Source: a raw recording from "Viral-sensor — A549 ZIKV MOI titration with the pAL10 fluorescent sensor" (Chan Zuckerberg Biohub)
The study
Live A549 human lung adenocarcinoma cells carrying a fluorescent Zika-virus sensor were filmed on a Dragonfly confocal in an uninfected control well and in wells given Zika virus at MOI 0.2, 1 or 5 (16 fields each). The collection is part of an effort to record viral-sensor timelapses. From general knowledge, not the record, such sensors are anchored in the endoplasmic reticulum and move into the nucleus when the viral protease cuts them.

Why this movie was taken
It is one field of the uninfected control, for comparison with the infected wells. Left: sensor fluorescence (white). Right: label-free phase of the same field, one plane. 0.412 µm per pixel; 100 frames, 30 min apart, 0 to 49.5 h after the first frame; time since infection in the experiment is not recorded. Fluorescence is a projection that may not span the whole cell depth, shown at gamma 0.7 with fixed contrast; the brightest parts can saturate. Bleaching, drift and focus are uncorrected. Fields of one well may overlap. The field was not chosen for its content and may be uneventful.

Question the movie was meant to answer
Without added virus, where is the sensor signal in the cells, and do its location, its brightness or the cells themselves change over about two days?

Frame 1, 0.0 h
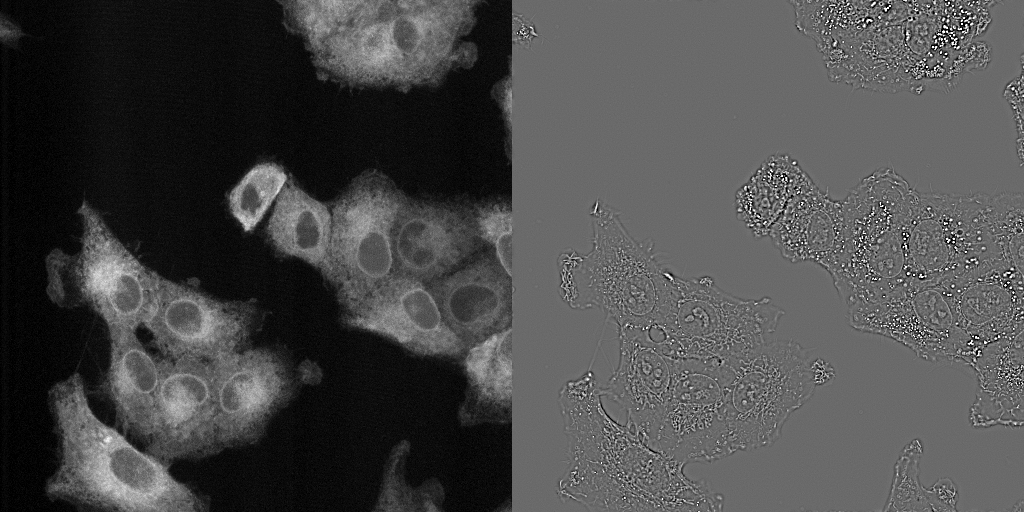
These A549 cells, a lung adenocarcinoma line with alveolar type II-like traits, carry a sensor that needs a viral enzyme to change its place. Sensors of this kind are generally tethered to the endoplasmic reticulum (ER), where flaviviruses replicate; the Zika protease cuts the tether and frees the reporter to enter the nucleus. No virus was added here, so the movie tests whether the sensor stays put while cells crawl, divide and crowd for two days.

At the start the sensor looks intact. It outlines most nuclei as a thin rim, as expected because the outer nuclear membrane is continuous with the ER, and it extends outward as a fine, grainy mesh that thins toward the cell edges. It is densest beside the nucleus, probably where ER is packed and the cell is thickest. Nuclear interiors are darker but not empty; signal from ER above or below the nucleus could account for the haze, though a little free reporter cannot be excluded.

The cells sit in loose islands with open space to spread into, bearing broad ruffled protrusions and thin threads between neighbours. Phase shows nucleoli and, in some cells, many refractile granules, perhaps lipid droplets or lamellar bodies. One small, compact cell at an island's tip is brighter, perhaps because its ER is concentrated in less area.

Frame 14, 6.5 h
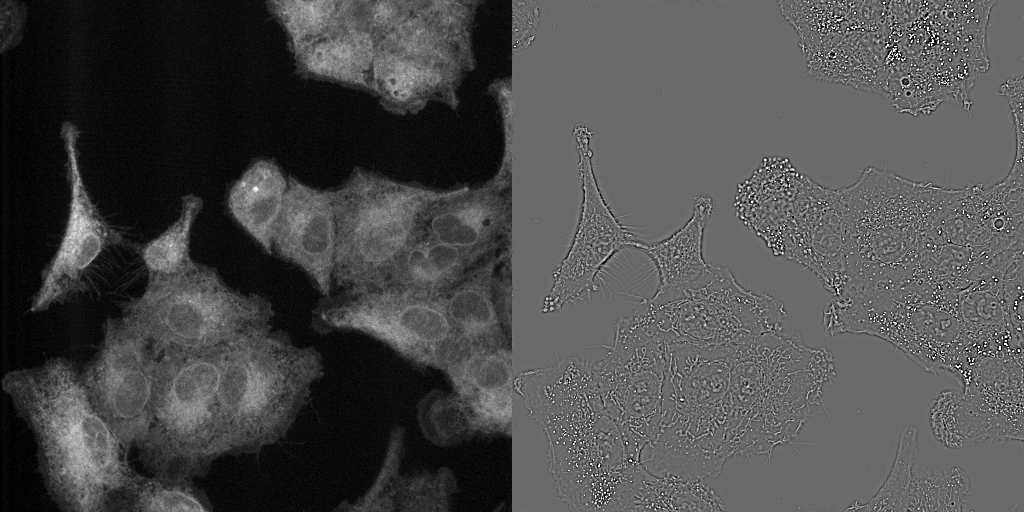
The uninfected cells are proliferating, and the sensor goes through division without ending up in the nucleus. At least six cells divide in this interval. The large cell below the left island is two rounded bodies at 1.0 h; its daughters, joined by a thin bridge at 2.0 h, then flatten and regain nuclear rims. One cell in the upper island and one in the right island have divided by 2.0 h, and another in each by 4.5 h. The left island's uppermost cell, still spread at 5.0 h, has pulled in on radiating retraction fibres at 5.5 h and is two smaller cells by 6.0 h.

Contracted cells with open space beside them brighten briefly, probably because the ER fills a thicker, smaller body; the one that rounds inside the right island at 4.0 h does not. In several, sensor surrounds a dark centre, probably chromosomes excluding ER. Rims return without bright nuclei, even where a daughter's nucleus is lobed around dense sensor by 6.0 h, which suggests the tether is intact, as expected without protease.

The compact tip cell has dimmed and gained a bright spot or two without spreading much, so compactness alone does not explain its earlier brightness.

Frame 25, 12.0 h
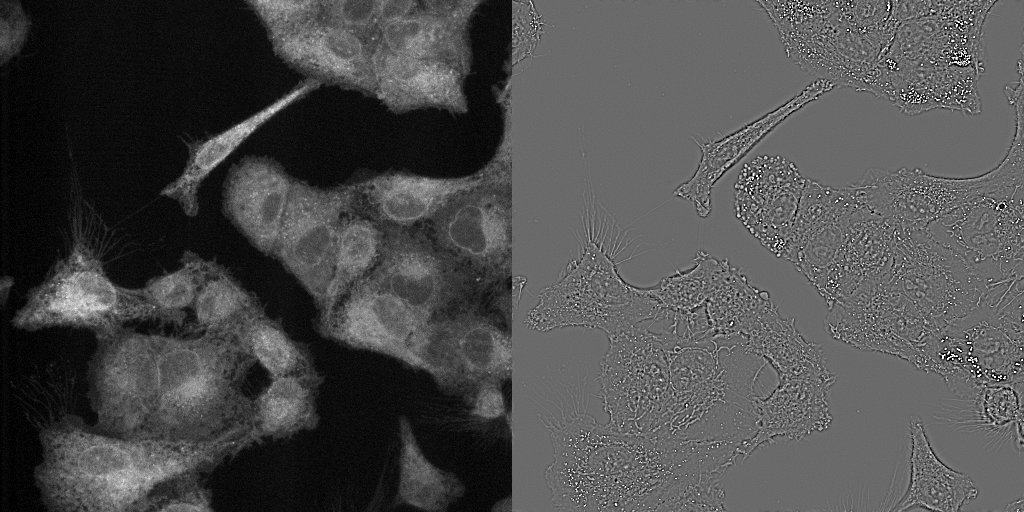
The uninfected cells keep cycling and moving, and the sensor still shows no convincing shift into nuclei. The left island's outermost cell, flat at 10.0 h, has contracted onto retraction fibres at 10.5 h and is two small bodies by 11.5 h. The cell above it, spread with a rimmed nucleus at 11.0 h, is round at 11.5 h with sensor ringing a dark centre, and by 12.0 h has two smaller nuclei; rounding and division therefore take about an hour. One cell in the right island rounds at 10.5 h and is a pair by 11.0 h. The newborn cells' nuclei look hazier than mature ones, probably because ER lies above and below them in thick cells, though some reporter trapped as the envelope reformed is possible.

One earlier daughter crawls off: it elongates, thins its rear to a tether by 11.0 h, and has released it by 11.5 h, with its front at the upper island by 12.0 h. Its sister pulls in its long process and stays bright, which again suggests brightness follows shape. The compact tip cell loses its bright spots and flattens slightly, so those were transient.

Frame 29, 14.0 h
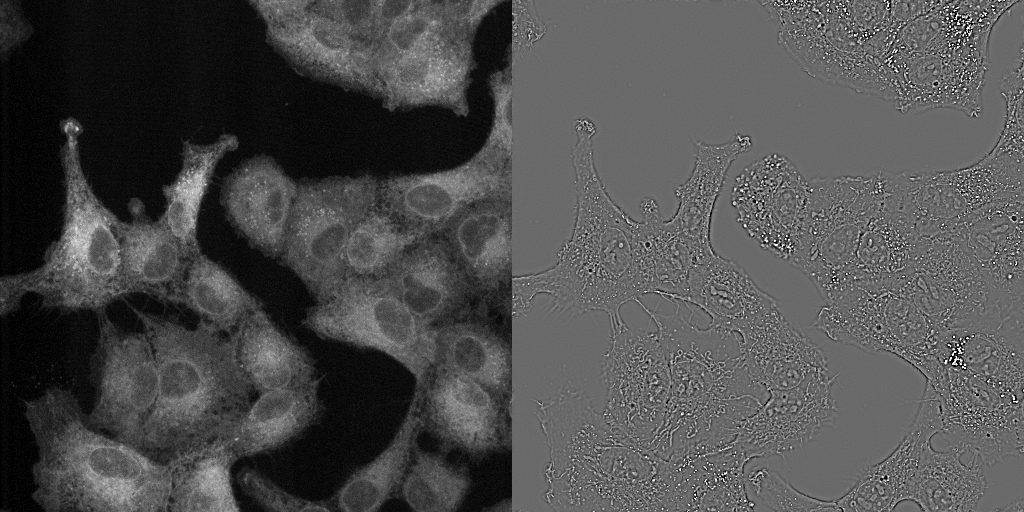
The uninfected cells are exchanging neighbours, and the migrating daughter reverses direction. By 12.5 h it is letting go of the upper island and pushes a ruffled tip from its former rear; by 13.0 h it has reached the left island, trailing retraction fibres, and at 13.5 h it works a thin process among the cells there. The contact at the upper island was evidently not kept, and probably Rac-driven actin assembly switched ends as myosin pulled in the old front. Its sister spreads where its retraction fibres lay, then narrows into a long arm with a bright, ruffled tip at 14.0 h. Near the right island, a cell entering from below sends a process up to it.

The newborn cells' nuclei, hazy at 12.0 h, become darker with clear rims as the cells flatten. That favours overlying ER as the main source of haze, although clearance of a little trapped reporter would look similar. No nucleus fills with sensor, so migration and reshaping redistribute the ER without mimicking cleavage.

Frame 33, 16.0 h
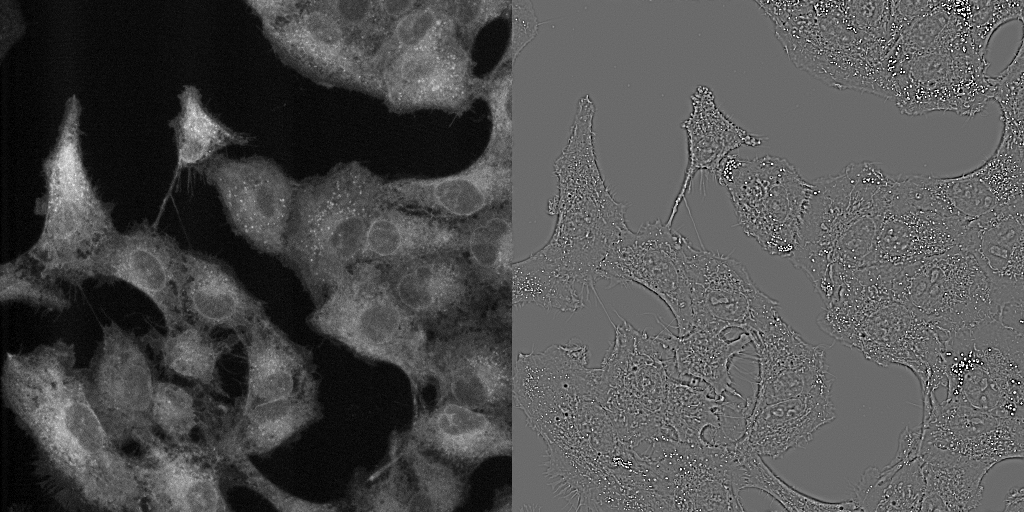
Another uninfected cell divides without a lasting move of sensor into the nucleus, while the sensor begins to gather in bright puncta elsewhere. The rounder of the two nuclei in the broad cells below the left island loses its crisp outline by 15.0 h, probably as mitotic entry begins. By 15.5 h that cell has contracted onto retraction fibres, with sensor ringing an irregular dark centre, as expected if condensed chromosomes exclude ER. By 16.0 h two small, separate cells occupy its place; their nuclei are not yet clear enough to judge.

Puncta that were sparse at 12.0 h are now scattered through the right island's tip cell and its neighbour, and through upper-island cells. On average they coincide with refractile granules in phase, so sensor is probably collecting on or in vesicles, perhaps lysosomes or autophagosomes. The nuclei of these cells stay dark.

The migrating daughter leaves the left island again. Its nucleus moves forward as its rear narrows to two roots by 15.0 h, then to thin tethers, one still long at 16.0 h. Myosin-driven rear contraction probably pulls it free of slow-releasing adhesions. Its sister's body shifts into its arm, leaving retraction fibres, with dense sensor-bearing ER ahead of the nucleus.

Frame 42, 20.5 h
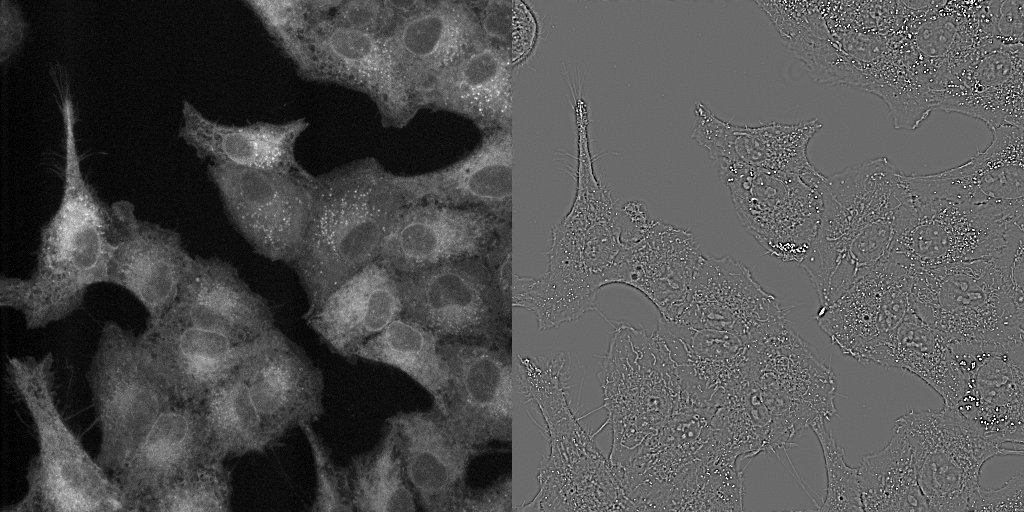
The uninfected cells add another division, and the sensor returns to the ER in all the daughters. At the edge of the right island a cell has contracted onto retraction fibres by 17.0 h, with sensor surrounding an irregular dark centre, and is two small, bright cells by 17.5 h. By 19.0 h each has a rimmed nucleus darker than its cytoplasm. The left-island pair, too unclear to judge at 16.0 h, has spread into the gap by 17.0 h and also regained rims, which again argues against cleavage.

Sensor puncta become more numerous in the older cells, reaching about 12 per 1,000 µm² of cell against 4 to 5 in the first hours. They cluster beside nuclei without entering them, as would fit gradual delivery of sensor to vesicles rather than release from its tether.

The migrating daughter settles along the right island's tip cell, ruffling from its free side, while its threads to the left island thin and are gone by 20.5 h. Its sister keeps switching protrusions: a broad lamella replaces the arm tip at 18.0 h, the arm re-extends by 20.0 h, then collapses to a thin shaft by 20.5 h. Dense sensor gathers beside the nucleus, probably because contraction draws ER back into the thicker body.

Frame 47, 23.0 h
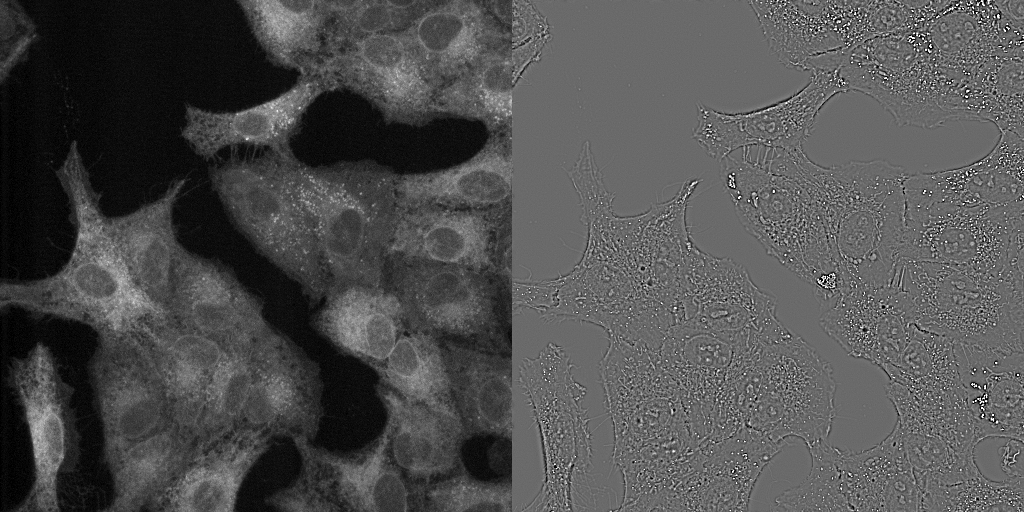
The uninfected cells spend this interval testing contacts, while the sensor stays in an ER-like mesh with many cytoplasmic puncta and dark nuclei. The sister abandons its arm by 21.0 h, leaving long retraction fibres, and sends a ruffled process that meets the right island by 21.5 h. That contact thins and is lost by 23.0 h. Meanwhile, the sister's other side spreads across the gap to the left island, closing it by 22.5 h, and dense sensor-bearing ER extends toward the new border.

The migrating daughter reaches the upper island by 22.5 h; by 23.0 h only threads span the gap opening beneath it, probably lingering adhesions to the right island's tip cell.

The lower-left cell withdraws onto a fan of fibres at 21.5 h and leaves view; an elongated cell enters by 22.5 h. It could be the same cell or a daughter, since any rounding would lie outside the field. Its nucleus, like the others, is no brighter than its cytoplasm, so vigorous remodelling still does not mimic cleavage.

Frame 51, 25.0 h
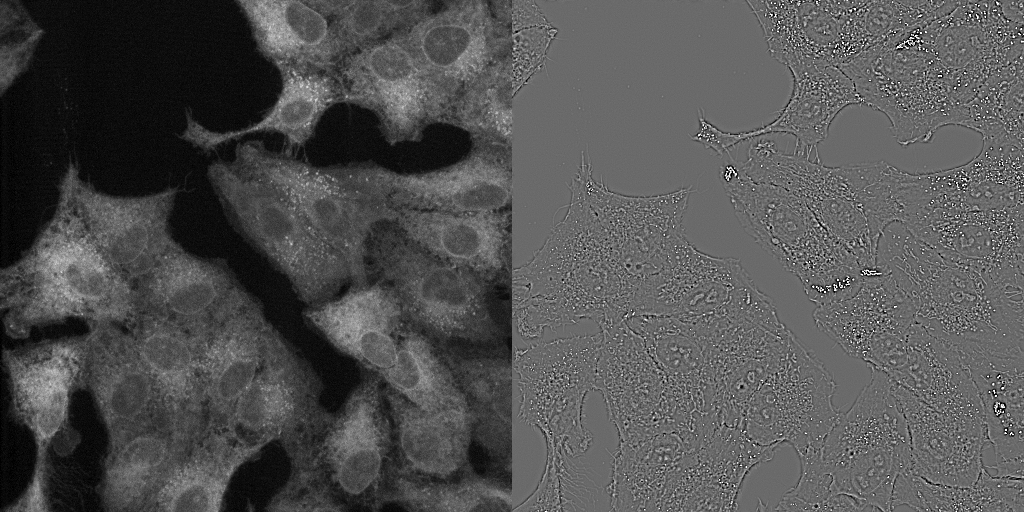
The uninfected cells are now mainly closing gaps, and no division is visible. The bright two-armed cell at the left island's upper edge sends out a ruffle between its arms at 23.5 h. Its left arm thins to a thread by 24.0 h as this lamella fills the space, probably through Rac-driven actin assembly, and sensor-bearing ER follows as a grainy mesh. Its nucleus loses its crisp outline by 25.0 h but remains darker than the surrounding cytoplasm; overlying ER could blur it, though early mitotic entry is possible.

The lower-left cell ruffles toward the island at 24.5 h and touches it by 25.0 h, its rear drawn into a narrow tether with retraction fibres. A right-island cell likewise pushes a ruffle into the gap at 23.5 h, and its body follows. The migrating daughter's nucleus shifts toward the upper island as its rear thins to a stalk, whose tip still ruffles. None of these movements drives sensor into nuclei.

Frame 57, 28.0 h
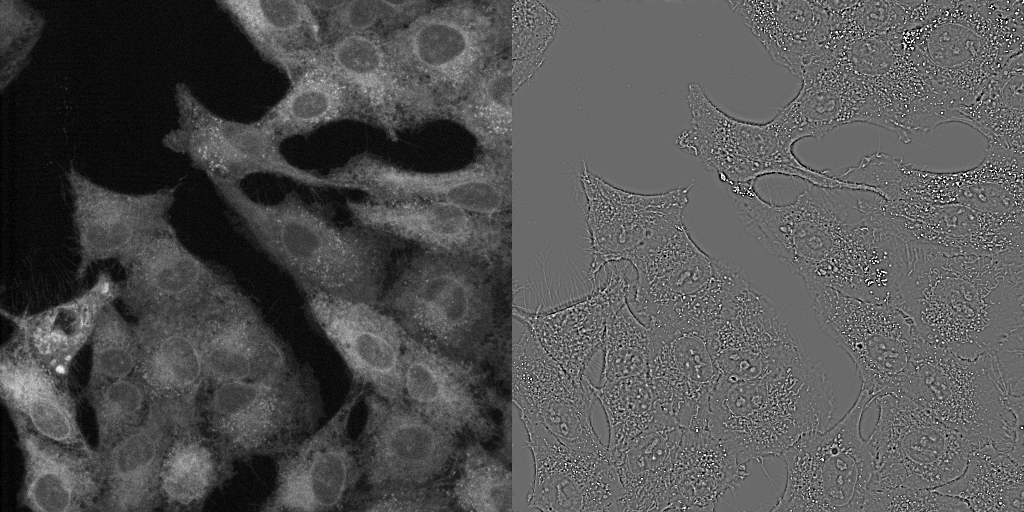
The uninfected cells resume dividing, and the sensor again returns to an ER-like pattern. Inside the left island, a cell with a rimmed nucleus at 25.5 h has contracted by 26.0 h, with sensor around an irregular dark centre. It is two small, rough-edged bodies by 26.5 h; they respread from 27.0 h and have rimmed nuclei by 28.0 h, with no nuclear filling. A cell at the field's lower edge also loses its nuclear outline by 26.5 h and rounds, probably dividing partly out of view.

The formerly two-armed cell regains a crisp nuclear rim by 27.0 h, so its blur at 25.0 h was probably not mitotic entry. By 28.0 h it has shrunk onto retraction fibres, with bright, coarse sensor around a dark centre. This probably is mitosis, though its bright blobs leave stress possible.

The migrating daughter retracts its stalk by 26.5 h. A right-island neighbour then advances into that space behind a ruffled front, its rear thinning into a long tail.

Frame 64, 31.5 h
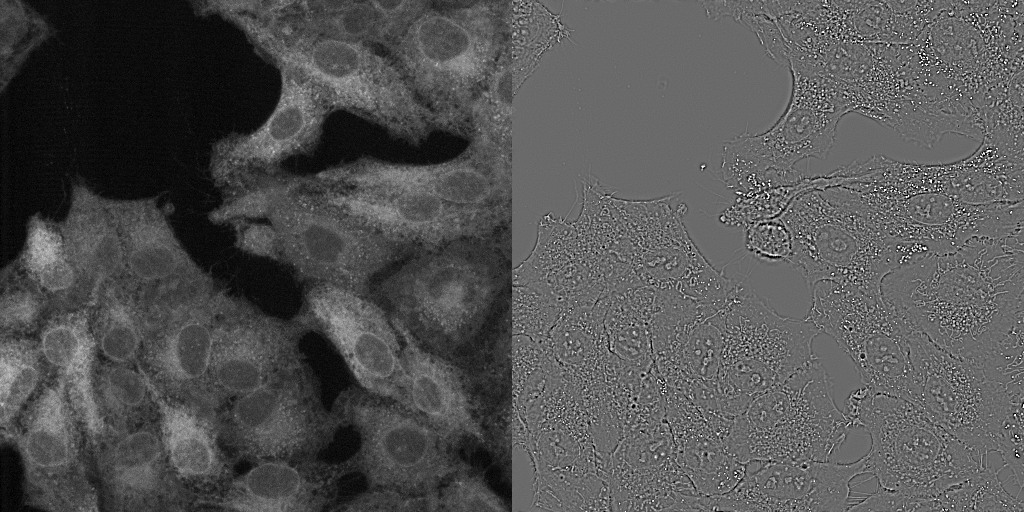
The uninfected cells complete two more divisions, and the daughters whose nuclei can be judged keep an ER-like sensor pattern. The coarse, contracted cell at 28.0 h was in mitosis: two small bodies replace it by 28.5 h. Both spread against the left island. One has a crisp nuclear rim by 31.5 h. The other's nucleus is hazier but dimmer than the dense sensor beside it, probably ER gathered on one side.

The right-island cell advancing behind its ruffle bridges to the left island by 30.0 h, contracts onto retraction fibres at 30.5 h and is a touching round pair at 31.0 h; one daughter is already ruffling by 31.5 h. Contact with the left island is lost as it rounds, while a lower one forms between the islands by 31.0 h. The round bodies are not especially bright, possibly because tall cells rise beyond the projection, so compact shape need not raise measured signal.

In a broad right-island cell, dense, grainy sensor presses into one side of the nucleus and hides part of its outline. The far rim can still be traced, and phase shows the nuclear boundary and nucleoli at 30.5 h. ER gathered around the centrosome, lying against and over an indented interphase nucleus, is likelier than mitotic entry or cleavage.

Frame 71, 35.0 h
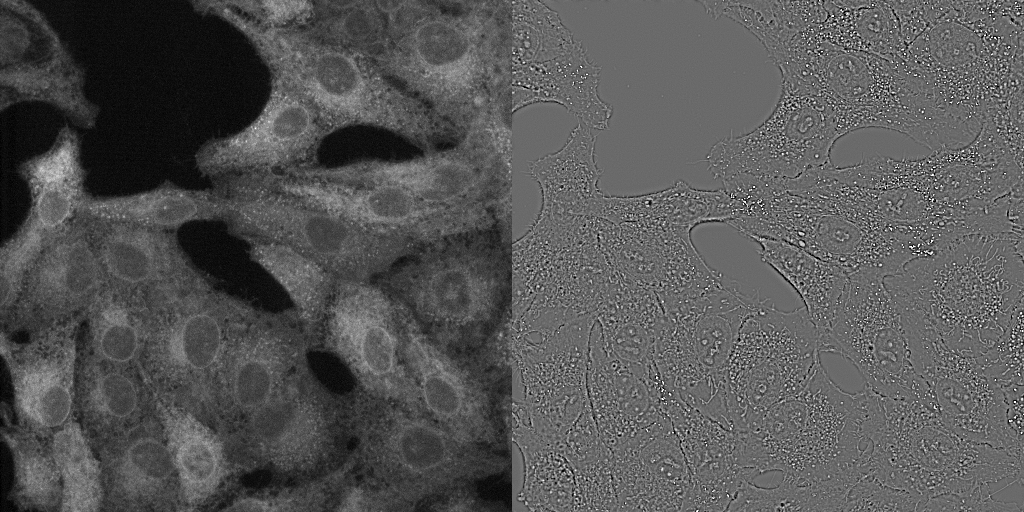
The newest uninfected daughters rejoin the sheet, and their sensor settles back into the ER. The upper daughter of the 31.0 h pair stretches toward the left island, touches it by about 33.0 h and bridges the islands by 34.0 h. Its sister flattens along the right island. Both had nuclear rims by 33.0 h, and neither nucleus fills with sensor.

The bright daughter at the left island's upper edge sends dense, sensor-bearing ER into an arm that lengthens until 34.0 h, then broadens into a ruffled front. A cell from above advances in turn, and the two appear to meet by 35.0 h.

The indented nucleus of the broad right-island cell still has a boundary and nucleoli in phase at 33.0 h, so it was in interphase then. By 35.0 h the nucleus is a dark ring around a bright centre and phase no longer shows clear nucleoli; ER in a deep fold of the envelope or the start of mitosis could produce this. In a bright cell in the lower part of the left island, the nucleus looks lobed at 33.0 h and later carries an internal streak. Both patterns probably reflect indented envelope or overlying ER; cleavage should give more even filling.

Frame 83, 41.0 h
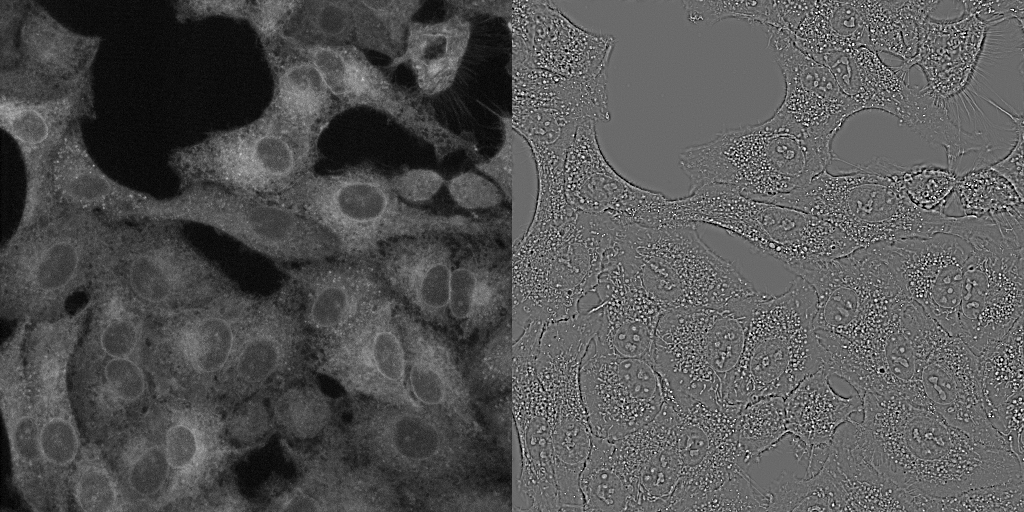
The uninfected cells enter a burst of division, and nuclei that have re-formed stay darker than the sensor-bearing ER around them. The broad right-island cell, whose nucleus was ring-shaped at 35.0 h, contracts onto retraction fibres at 35.5 h around an irregular dark crescent, probably chromosomes seen beside the spindle, and is two bodies by 36.0 h. Mitosis therefore took about an hour once the cell began to contract or shortly before. Its daughter nuclei regain rims and lie pressed together by 38.0 h, but phase shows a cell border between them, so they are separate daughters rather than one binucleate cell.

An upper-island cell rounds at 38.5 h and is two small bodies by 39.0 h, opening a wider strand-crossed gap; both have rimmed nuclei by 41.0 h. Another division below the gap gives two bodies joined at a narrow point at 41.0 h, while a rounded pair deeper in the sheet comes from a cell that contracts at 40.0 h and is pinched in two at 40.5 h. These pairs are too hazy to judge. The upper-right cell, spread at 40.0 h, is now on retraction fibres with sensor around a dark centre, probably in mitosis.

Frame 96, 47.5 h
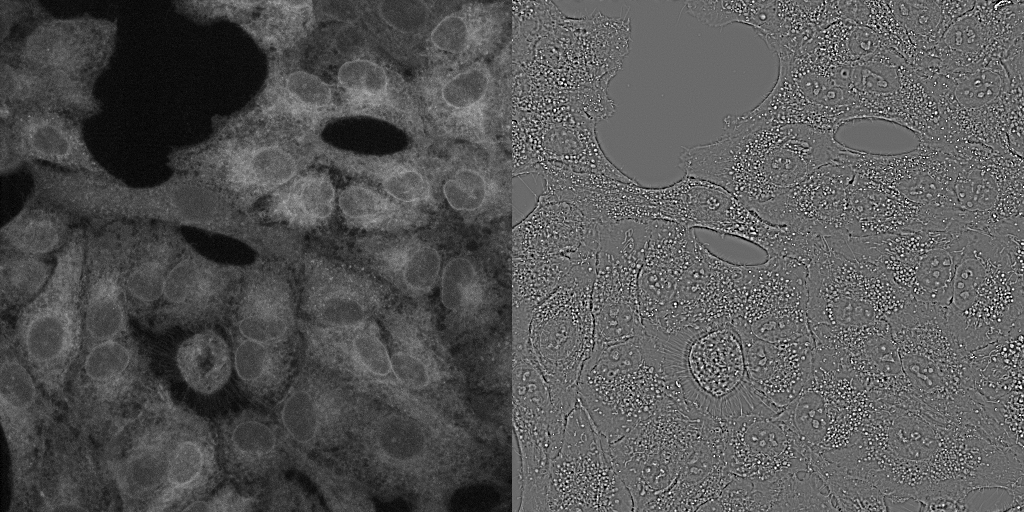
The uninfected cells keep up their burst of division, and their nuclei re-form without filling with sensor. The 41.0 h pair below the gap has rimmed nuclei by 42.0 h; one is cleft, probably because its envelope closed around an uneven chromosome mass. The upper-right cell also has two rimmed daughters by 42.0 h. Deeper in the sheet, one cell rounds at 42.5 h and is two bodies at 43.0 h, and another, with an irregular dark centre at 44.0 h, is two by 45.0 h.

At 46.5 h the neighbour below the gap and a left-edge cell ring dark centres with sensor; each is a pair by 47.0 h. Another cell is now rounded on radial retraction fibres, probably in mitosis.

Spreading cells shrink the gap opened by the 39.0 h division from about 1,000 µm² at 41.0 h to a smooth oval of about 340 µm² at 44.0 h, then closure stalls. Young nuclei look hazy, probably from overlying ER in crowded, thicker cells. The two pressed nuclei stay side by side with a border between them in phase, as expected for separate daughters.

